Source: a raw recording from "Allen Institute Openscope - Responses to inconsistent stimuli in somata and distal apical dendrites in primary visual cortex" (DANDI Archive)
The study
Mice were habituated to head-fixation on a running disc and to repeating, consistent visual stimuli. Inconsistent events were then introduced during two-photon calcium imaging of layer 2/3 or layer 5 pyramidal neurons, at cell bodies or distal apical dendrites. The study asks how these compartments respond to pattern-violating stimuli and whether this changes with experience.

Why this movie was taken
It is one excerpt of many recordings (50 sessions, 13 mice), not chosen for its content, from session 1 of 3 deposited for this animal. Awake female mouse 418779, 84 days old, Rbp4-Cre_KL100;Camk2a-tTA;Ai93. One fluorescence panel: layer 5 cell bodies in primary visual cortex, 375 µm deep; GCaMP6f brightens when calcium rises with activity. Squares flow leftward (temporal to nasal) at 50 degrees/s throughout; from 12.9 to 15.9 s, 25% reverse direction. The mouse barely runs (0 to 1 cm/s); mean pupil diameter is 0.32 to 0.42 mm until about 42 s, then rises to 0.57 mm. The 160 frames cover 0 to 47.58 s, about 0.3 s apart, each averaging 9 raw frames, so faster changes are blurred. Pixels 0.781 µm (field about 376 by 386 µm). Motion-corrected by the authors, edges cropped, lightly smoothed, fixed contrast, gamma 0.8; no bleaching correction; possibly rotated or mirrored.

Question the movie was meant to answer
Does fluorescence in layer 5 cell bodies change during the flowing squares, including the inconsistent flow, and if so where and when?

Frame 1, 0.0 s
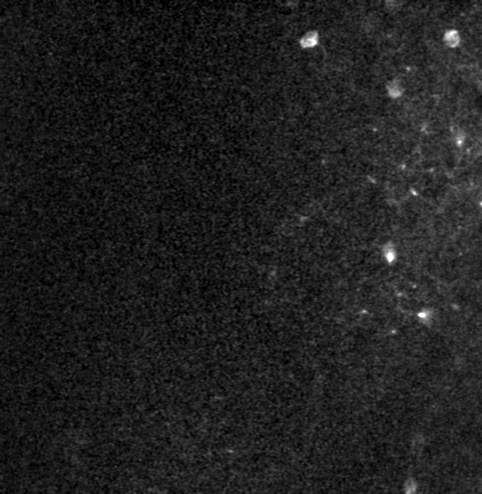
Layer 5 pyramidal neurons are primary visual cortex's main output cells. Their cell bodies and basal dendrites receive thalamic and local input, while their apical dendrites climb to layer 1, where feedback from higher areas arrives. Spikes open voltage-gated calcium channels, and GCaMP6f brightens within tens of milliseconds, then fades over several hundred, so each 0.3 s frame reports recent firing rather than single spikes. The experiment asks whether cells adapted to steady flow signal when a quarter of the squares reverse, as predictive-processing models propose for mismatches between expected and actual input.

Now the flow is consistent, the mouse is nearly still and its pupil is fairly small, suggesting low arousal. Only a handful of somata, roughly 13 µm across, stand out, all toward one side of the field. Some appear patchy or brighter at the rim, as expected when the indicator is mostly excluded from the nucleus. The small puncta among them are probably neurites crossing the plane, including apical trunks; two intense spots sit against dimmer, soma-like bodies. The darker region may hold silent cells, few expressing cells, or tissue shadowed by an overlying vessel. A single frame cannot separate high calcium from strong expression, so this is only a baseline.

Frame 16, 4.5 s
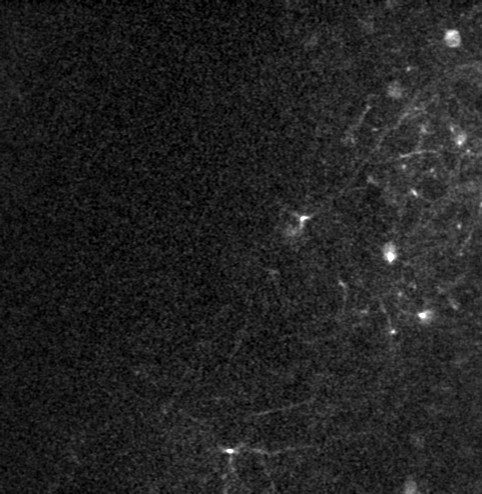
Layer 5 neurons are firing in sparse, brief bouts while the flow stays regular, so none of this can be a mismatch response. The upper soma that was bright at the start was in a calcium transient: it holds about four times its resting fluorescence until 0.3 s, then falls roughly by half per frame and stays faint after 1.5 s, as expected when GCaMP6f unbinds calcium after spiking stops. Between 2.4 and 3.6 s, isolated neurite spots flash at different sites.

At 4.5 s, several branched arbors brighten together. In the previously dark lower region, a punctum that was faint at baseline becomes a bright node with processes radiating from it, so that area contains expressing neurites that had been quiet. This supports the earlier reading of puncta as apical trunks, here probably giving off oblique branches. Spikes backpropagating from a soma below the plane could open dendritic calcium channels this way; a local dendritic spike is an alternative. A second bright node, nearer the dense cluster, lights together with a soma-sized body touching it, so it is more likely the base of a dendrite on a slightly out-of-focus cell body. The steadily bright bodies change little, suggesting strong expression or sustained high calcium.

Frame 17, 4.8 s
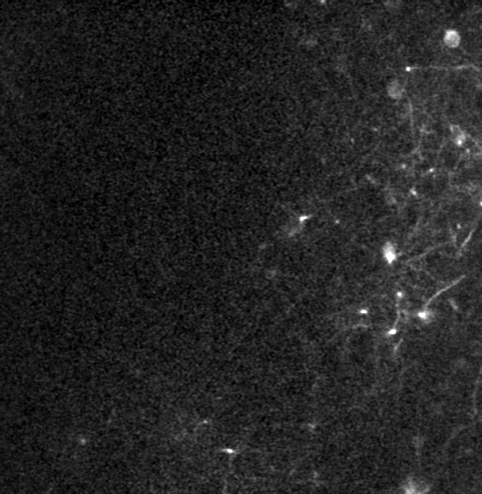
Firing passes to a different set of layer 5 cells within one frame, still under regular flow. The arbors lit at 4.5 s lose most of their thin branches while their nodes stay bright. Thin dendrites, with more membrane per volume, generally clear calcium faster than thick trunks, and their dim signal also drops into noise sooner.

Meanwhile, two neighbouring puncta brighten along with a process running between them, a third punctum lights nearby, and an upper one gains a long, straight neurite. These probably belong to several neurons, with spikes invading branches near the plane. The brightest body fires too: outside its saturated spot its fluorescence rises by about a third, and a process appears at its base, so it is not simply a constant, strongly labelled cell. A soma at the lower edge brightens slightly. Slight axial brain movement could swap thin neurites in and out, but the unmoved somata and persistent nodes argue against a large shift.

A process ending against the other intense spot brightens strongly, but the dim body there rises by only about a tenth. That process therefore more likely belongs to another neuron, perhaps the one owning the linked puncta, and merely passes the spot.

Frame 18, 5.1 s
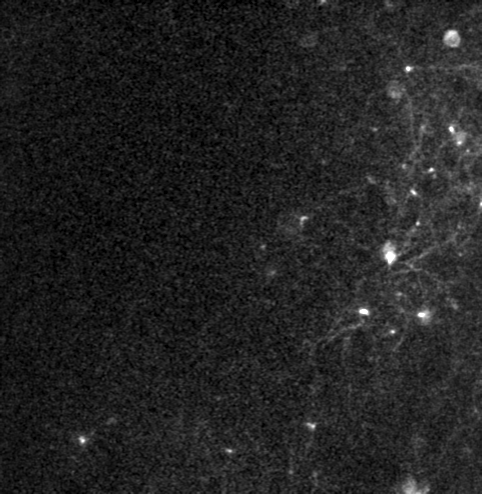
The layer 5 cells' activity keeps turning over under unchanged regular flow, with most bouts visible for one to three frames. The brightest body is at the peak of its bout: outside the saturated spot it is more than a third above rest, and thin branched processes now radiate from its base, as expected if spikes invade its basal dendrites. The two linked puncta from 4.8 s fade along with the process joining them, and the process beside the other intense spot disappears while that spot and its soma-like body stay as before. Calcium clearance from thin dendrites can be this fast, and GCaMP6f can lose most of a small transient in 0.3 s.

Other cells rise instead. The third punctum brightens further and a branched process now shows beside it, probably an oblique dendrite invaded by spikes. A punctum beside an upper soma and two in the lower, darker region also brighten, so firing there is scattered rather than synchronous.

The node with the attached soma-sized body keeps dimming, its body fading with it, so its outline shrinks from a wedge to a hook. Calcium leaving both parts of one cell explains this without a focal shift, although fine neurites elsewhere could still slip in and out of the plane.

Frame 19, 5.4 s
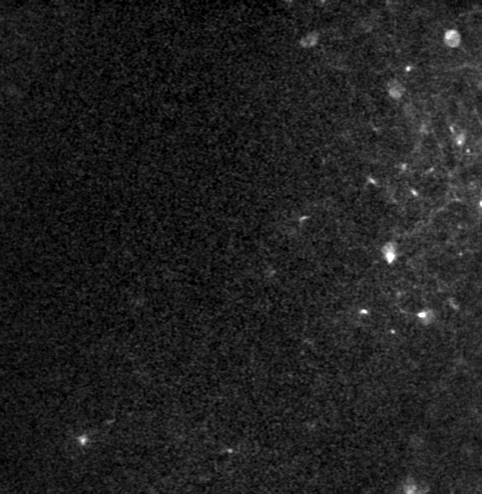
Most dendrites that lit at 5.1 s are now losing calcium signal under unchanged regular flow. The brightest body drops toward rest and its basal branches fade, as do the branch below the neighbouring node and the long upper neurite, while the nodes themselves remain visible. This again fits small transients that drop below detection first in thin branches. In the darker lower region the two recently brightened puncta part ways: one almost disappears, while the other keeps nearly all its signal, so its neuron is probably still firing.

Activity has not stopped everywhere. The upper soma that was active at the start of the recording brightens by about 60%, a short neurite segment lights up above the brightest body, and a different thin process runs diagonally nearby. A thin process also shows at the intense spot lower down, but the soma-like body there does not change, so this says little about firing in that cell.

The upper soma's rise is most simply a new spiking bout, because the two other upper somata stay within a few percent of their earlier level. The remaining hook-shaped node continues to dim as before, which is decay rather than evidence of a focal shift.

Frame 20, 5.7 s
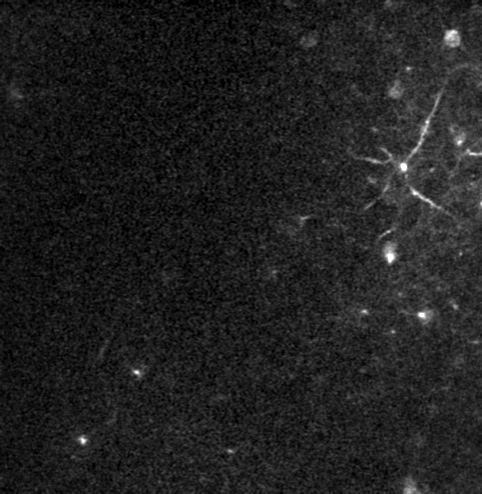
One layer 5 neuron has just fired strongly, most likely a short burst, while the flow stays regular. A punctum that was faint at 5.4 s becomes intensely bright, and several dendrites radiating from it light up together, one reaching more than 60 µm. The node is about 6 µm across, roughly half a soma's width, so it is probably an apical trunk in cross-section giving off oblique branches, with its soma below the plane. Calcium rising in nearly all branches at once favours backpropagating spikes over a local dendritic spike confined to one branch. The lower branch starts at a spot already visible at 5.4 s, so that isolated punctum may belong to this cell.

A focal shift cannot easily explain this, because neighbouring bodies stay in place and change little. Firing is scattered elsewhere: a punctum near the upper cells gains a process, and a new one appears in the darker lower region. Meanwhile, the diagonal process from 5.4 s and several puncta fade.

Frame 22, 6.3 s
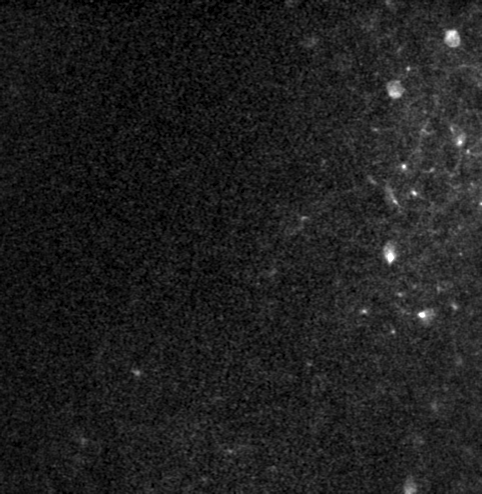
The neuron that burst at 5.7 s has stopped firing strongly, and calcium is being pumped and buffered back down. Its branches fall to about half by 6.0 s and are nearly gone by 6.3 s, while the node stays intense at 6.0 s before shrinking to a small punctum, so the thick trunk again outlasts its thin branches. Without renewed brightening, a single brief burst is the simplest reading.

The branch that starts at the separate spot loses its signal at the same pace as the others. This supports my linking it to the bursting cell, although the spot itself persists and a second trunk active at the same moment cannot be excluded.

Meanwhile, an upper soma brightens by about three quarters at 6.0 s and is still well above rest at 6.3 s. Its neighbours do not rise with it, which favours new, probably continuing spiking over a focal shift. A tapered process also appears below the fading node, probably part of another cell, as two puncta in the darker region fade. Flow is still regular, so this is ongoing turnover, not a mismatch response.

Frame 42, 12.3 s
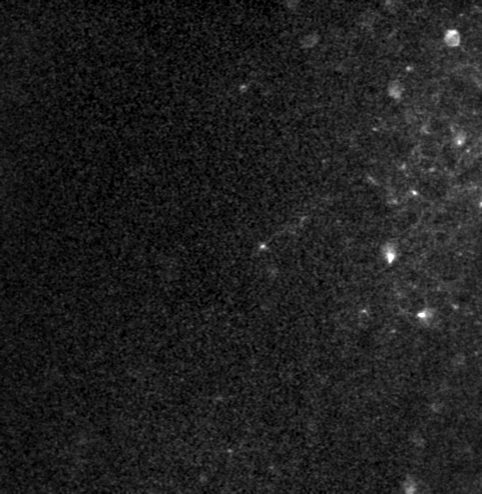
Layer 5 firing settles into a sparser phase under regular flow. The upper soma that was bright at 6.3 s stays raised until 6.9 s and dims by 7.2 s, so its spiking lasted about a second. The burst cell's node stays faint, with no sign of a second strong burst, and the tapered process below it is almost gone by 7.2 s. Another upper soma, the one active at the start, brightens modestly at 7.8 to 8.1 s and nearly doubles for one frame at 8.7 s. A punctum beside the upper node flashes at 8.4 s and is dim by 9.3 s, again a brief transient.

Two cells then probably fire in turn in the darker region. One punctum rises at 11.7 s, peaks at 12.0 s and is already fading at 12.3 s, when another lights with a thin dendrite about 40 µm long. That dendrite reaches the spot that lit with a soma-sized body at 4.5 s, probably part of the same branch, although it could merely cross it. The stable main somata argue against a large focal shift. This precedes the reversal at 12.9 s, so it is spontaneous or flow-driven activity, and any mismatch response must exceed such turnover.

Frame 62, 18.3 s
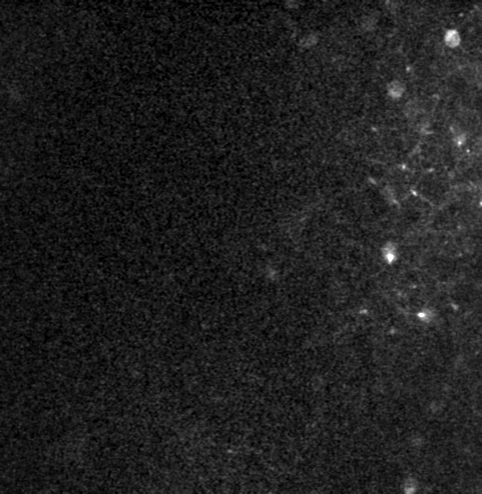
The visible layer 5 cells show no coordinated calcium response when a quarter of the squares reverse, although one soma is active. The two cells that fired just before, in the darker region, are quiet by 12.9 s, so their bouts ended before the reversal could affect them. The upper soma active at the start of the recording roughly doubles at 13.5 s, 0.6 s after onset, and again at 15.0 s, each time for about one frame, while most neighbouring bodies barely change. Such lone flashes argue against a focal shift and match this cell's behaviour at 8.7 s under regular flow. Two in 3 s could be a weak response or chance. One punctum about 35 µm from the brightest body also lights at 15.3 s and is gone by 15.6 s. Overall the field is quieter than in most 3 s stretches before it.

After regular flow returns, a soma-like body above the brightest body, previously almost silent, more than doubles at 16.5 s and rises again at 18.0 s. At 18.0 to 18.3 s branches of the cell that burst at 5.7 s show faintly, probably weak transients.

Low arousal and the 75% of squares still flowing normally may have limited any mismatch drive. Small changes in near-saturated bodies, or responses in unseen cells, remain possible.

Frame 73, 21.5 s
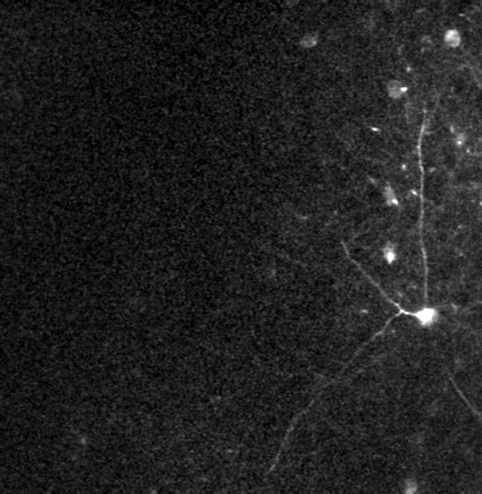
A layer 5 neuron fires strongly, probably a high-frequency burst, about 5.6 s after regular flow resumed. The body beside the lower intense spot is still at rest at 21.2 s. By 21.5 s it is almost three times brighter across a soma's width. A short stem forking into two branches and a long straight neurite light with it; the lower branch ends about 170 µm from the soma, the straight neurite runs about 150 µm and the upper branch is shorter. Such widespread calcium favours spikes backpropagating into dendrites, probably basal ones near this plane. The stem leaves from the intense spot, so the spot may be a dendrite base; this cell had mostly been quiet, not continuously active as first suggested.

Other cells fired first. A punctum with a thin dendrite, the pair seen at 12.3 s, is bright from 19.5 to 20.0 s. At 20.0 s the trunk between two upper somata lights with its straight neurite and two more processes, a larger version of its bout at 4.8 s. At 21.2 s an upper soma more than doubles and an arched neurite lights near it. With the burst, a punctum beside an upper soma, another nearby and a soma-like body brighten, hinting at shared input. The delay argues against a direct mismatch response; spontaneous or flow-driven firing is likelier.

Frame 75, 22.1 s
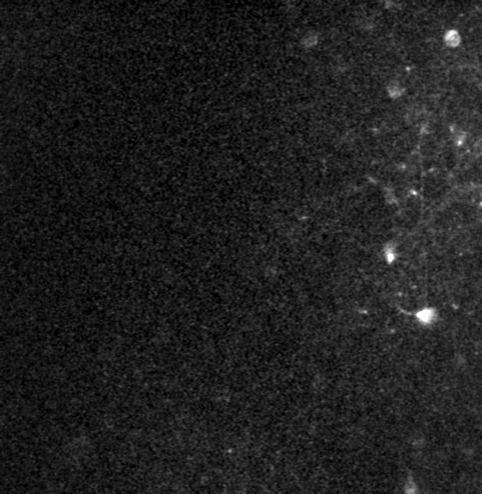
The bursting layer 5 neuron has probably stopped firing strongly, and calcium is being pumped and buffered back down, first in its thin dendrites. At 21.8 s the soma and the stem are as bright as before or brighter, while the two forked branches and the long straight neurite have each lost roughly 10 to 20% of their signal. By 22.1 s the branches are lost in noise or nearly so, the straight neurite is a faint trace at about an eighth of its peak, and only part of the stem remains. The straight neurite looks more persistent only because it started bright; it fades in step with the branches. The soma, though dimming, is still about twice its resting level. Its larger volume per membrane area slows clearance, and display saturation hides its true peak. A separate dendrite segment below the soma rises with the burst and fades at least as fast, so it may belong to this cell, running partly outside the plane.

The puncta active with the burst mostly collapse by 21.8 s, suggesting smaller, briefer transients. This weakens, but does not exclude, shared input.

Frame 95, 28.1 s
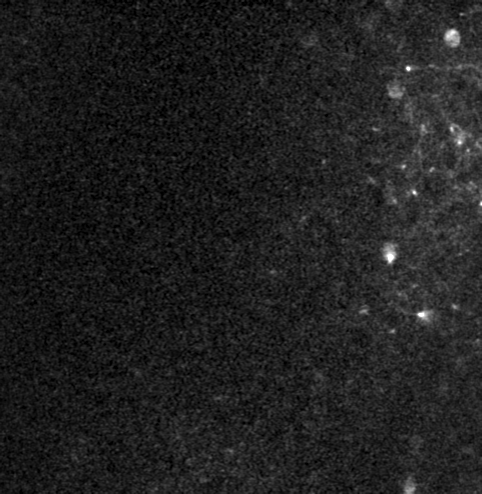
The layer 5 cell that burst at 21.5 s returns close to its pre-burst calcium level, with no sign of a second strong burst. Its soma loses more than half of its rise within about 0.6 s of the peak, is clearly dimmer by 23.0 s and is mostly recovered by 25.1 s, well after its dendrites. The first part of this fall is ordinary for GCaMP6f; the uneven tail between 23 and 25 s probably reflects a large calcium load or some continued spiking. The intense spot at the stem's base persists, which fits a thick, strongly labelled dendrite base better than sustained firing.

Elsewhere, sparse bouts continue under regular flow. The punctum beside an upper soma that lit with the burst flashes again at 22.4 and 23.6 s. A punctum beside the burst cell peaks around 24.0 s, another flashes in the darker region at 25.1 s, and at 27.2 s the soma-like body above the brightest body brightens while a faint, soma-sized body appears in the darker region. By 28.1 s, the punctum between two upper somata lights with its straight neurite reaching about 60 µm to the field edge, as at 20.0 s, probably a trunk and oblique branch invaded by spikes. The scattered timing, more than 8 s after the reversal ended, points to ordinary turnover.

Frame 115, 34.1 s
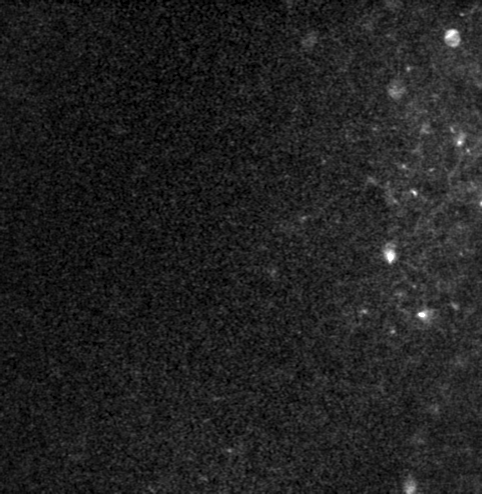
The visible layer 5 cells keep firing in occasional short bouts under regular flow, and the brightest body is now among them. At 28.4 s several thin dendrites radiate from its base, reaching tens of micrometres to either side below it, as its soma brightens by about a quarter outside the saturated spot. They fade within a frame or two, and a similar, weaker set appears at 33.2 s. Spikes invading basal dendrites explain this best, so this cell is alive and firing intermittently, and its steady appearance comes largely from display saturation.

The trunk between the two upper somata dims by 29.0 s and then fires again at 31.4 s, filling its straight neurite to the field edge and a second process, as it did at 20.0 s; the branches are largely gone by 31.7 s while the punctum takes longer. A punctum beside the earlier burst cell lights in the same frame, which could be shared input or chance.

In the dense cluster, short neurite segments strengthen and fade between 29.0 and 30.2 s, which fits small transients in different cells. The other main somata barely change and the earlier burst cell remains near baseline. With the pupil still small, low arousal may keep bouts sparse, though steady flow may also drive these cells only weakly.

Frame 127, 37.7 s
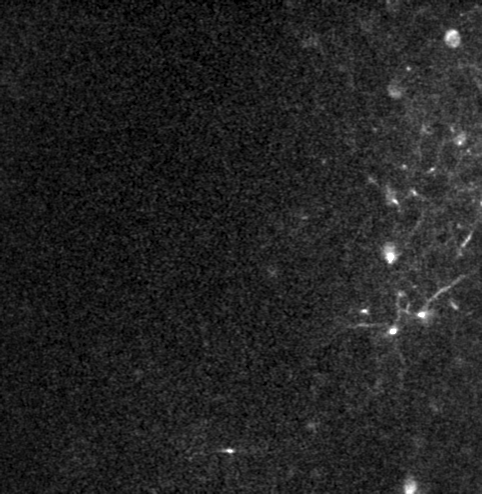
Several layer 5 neurons now fire strongly in turn under unchanged regular flow. By 35.9 s the soma at the lower edge is about three times brighter and its dendrites fill with calcium for over 100 µm, most likely spikes from a burst backpropagating. The branches are largely lost by 36.5 s, while the soma keeps most of its rise until 37.1 s and is still well above its earlier level at 37.7 s. That is slower than the first burst cell, so some spiking probably continued.

At 36.2 s the brightest body fires its strongest bout so far: outside its saturated spot it rises by about 60%, and dendrites radiate from it in several directions, the longest traced for about 90 µm. They repeat the courses seen at 28.4 s, confirming that they belong to this cell.

At 37.1 s two nodes light with radiating branches, one in the darker region, where the same arbor lit at 4.5 s, and one beside the earlier burst cell. Both arbors largely fade by 37.7 s, when another node and its branches brighten, along with a process of about 45 µm reaching the burst cell's intense spot. The same pairing occurred at 4.8 s while that cell's soma stayed quiet, so the process belongs to the node's neuron or a partner, not to the burst cell.

About 20 s after the reversal ended, a direct mismatch response is unlikely. The pupil is still small, so low arousal does not prevent such firing.

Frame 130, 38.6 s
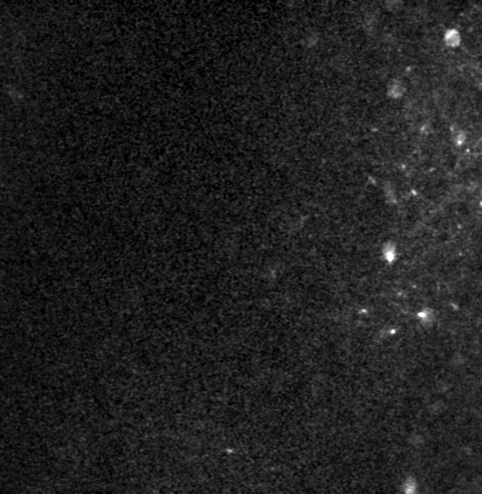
Several layer 5 neurons now fire nearly together, so the staggered bouts I stressed at 37.7 s partly converge. At 38.0 s the node active at 37.7 s extends its visible branches to about 70 µm, suggesting renewed or continuing spikes invading the arbor. Within the same frame a nearby punctum brightens, thin dendrites appear beside the brightest body, and long neurites light near the upper somata. Those somata barely change, so the passing neurites may belong to cells outside the plane. Shared input or chance overlap could explain this, and a brief focal shift may add a few neurites, though the somata stay in place.

The activity is short: most thin branches dim by 38.3 s and are lost by 38.6 s, leaving nodes. The process reaching the earlier burst cell's intense spot lasts through 38.3 s in step with the node's own branches, as it did at 4.8 s, and the burst cell's soma rises by only about 14%. That supports assigning it to the node's neuron, with no clear event in the burst cell. The punctum in the darker region also fades. With flow unchanged, this remains spontaneous or flow-driven firing.

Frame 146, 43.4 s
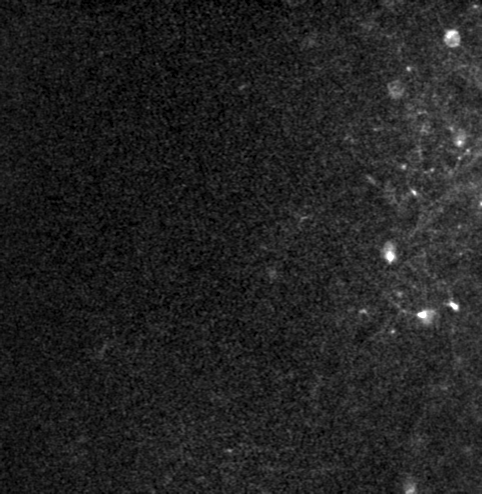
Layer 5 firing continues as short bouts in different cells under unchanged regular flow, with no sustained population-wide rise as the pupil begins to widen around 42 s. The puncta left bright at 38.6 s dim by 39.5 s. One of them, to the side of the burst cell, flashes at 40.1 s, is dim at 41.0 s, and lights again with thin branches at 42.2 to 42.5 s, suggesting separate bouts in one trunk. A soma-sized body with a dim centre appears beside it earlier, at 41.6 and 41.9 s, and is gone when the branches light, so it is probably a different neuron.

At 41.9 s the cell that burst at 5.7 s fires again: its node and the same branches, including the one starting at a separate spot, light together and are gone by 42.5 s. That repeat favours a single neuron. A long dendrite beside the brightest body lights at 40.7 s.

At 43.1 s a punctum next to the burst cell becomes intense with processes spanning about 75 µm, the arbor seen at 37.1 s. It is still bright at 43.4 s as the burst cell's soma and stem base brighten modestly. The sequence could reflect shared input, but it cannot be tied to rising arousal.

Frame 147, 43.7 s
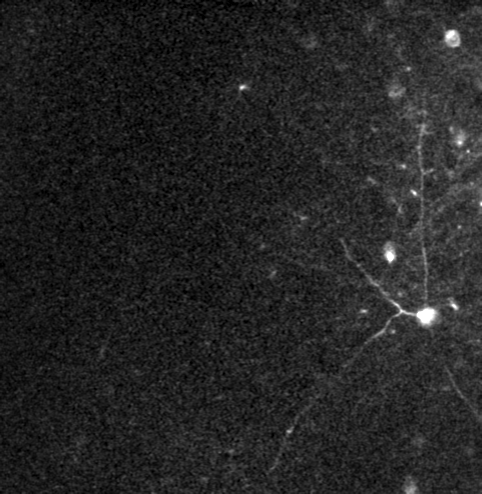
The layer 5 cell that burst at 21.5 s fires strongly again, probably another high-frequency burst. Calcium fills its soma and the same tree: the stem, both forked branches, the long straight neurite of about 150 µm, and the separate segment below the soma. That segment's repeated co-activation strengthens the case that it belongs to this cell. The lower branch again ends about 170 µm from the soma and is dimmest partway along, so this dendrite probably dips slightly out of the plane before returning to it. Near-simultaneous filling of so many branches again favours backpropagating spikes; in V1 layer 5 cells, calcium events confined to one dendritic branch were rare, about 3% in apical tufts [PMC6974354].

The modest rise at 43.4 s was probably this burst's onset, caught late in the averaging window, rather than a weaker bout. The neighbouring punctum now dims as this cell peaks, weakening the shared-input idea, while a punctum in the darker region brightens.

The reversal ended about 28 s ago, so a direct mismatch response is unlikely. The pupil is widening, but this cell also burst when it was small, so arousal is not required.

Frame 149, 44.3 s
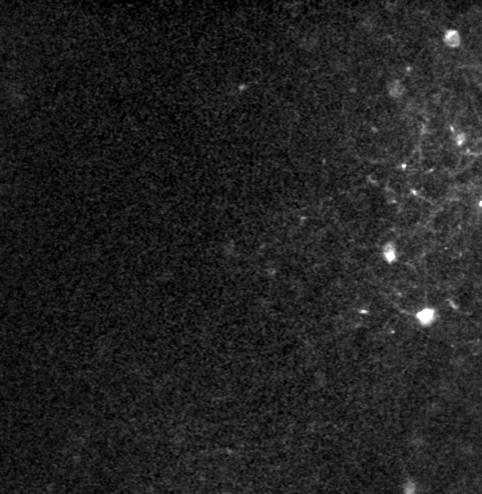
The layer 5 cell that burst is recovering, and its soma again outlasts its dendrites. At 44.0 s the tree is still filled, but the forked branches and the separate segment have lost roughly 15 to 25% of their signal, while the long straight neurite is about a third brighter than at 43.7 s. By 44.3 s all have collapsed to roughly a quarter of their earlier level or less, the straight neurite being a broken faint trace and little of the stem remaining, yet the soma stays intense. After the first burst the straight neurite faded in step with the branches, so its later peak here is not a fixed property of slow calcium handling. Extra spikes reaching it late in the burst, or local input onto it, could explain the difference; one event cannot decide.

At 44.0 s another cell probably fires near the field edge: a spot there enlarges as a process about 50 µm long and a second neurite light up, converging close to it. The process follows the course of the diagonal one seen at 5.4 s. Both fade by 44.3 s, suggesting brief spike invasion, as two other puncta strengthen. This sequence fits ongoing turnover; the widening pupil may contribute, but so few cells cannot show that.

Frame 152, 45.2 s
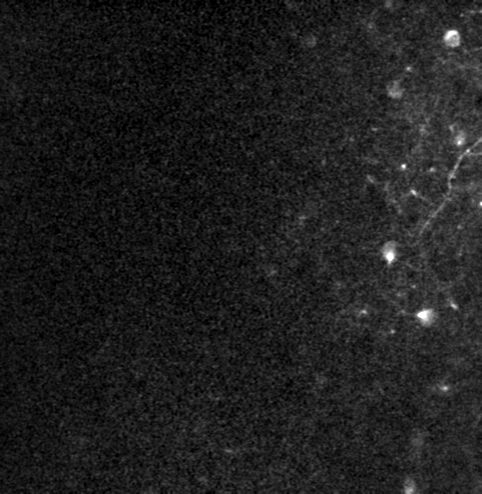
The burst cell clears its calcium again while a different layer 5 neuron probably fires. By 45.2 s most of the burst cell's soma has dimmed, its dendrites are largely lost and the intense spot at the stem's base stands out once more. This repeats the dendrite-first recovery and supports the spot being a persistently bright dendrite base.

At 45.2 s another neuron's dendrite, almost absent at 44.9 s, lights for about 90 µm from the field edge toward the brightest body. It runs through a spot near the edge already visible at 44.3 s, where a short side process joins, so that spot is probably a branch point. The dendrite ends short of the brightest body, which barely changes, so its soma is probably elsewhere. With mainly one branch visible, backpropagating spikes and a local dendritic spike cannot be separated. A weaker segment on a similar course at 44.6 s had vanished by 44.9 s and may belong to another neurite.

A punctum in the darker region also brightens, again sparse turnover under regular flow.

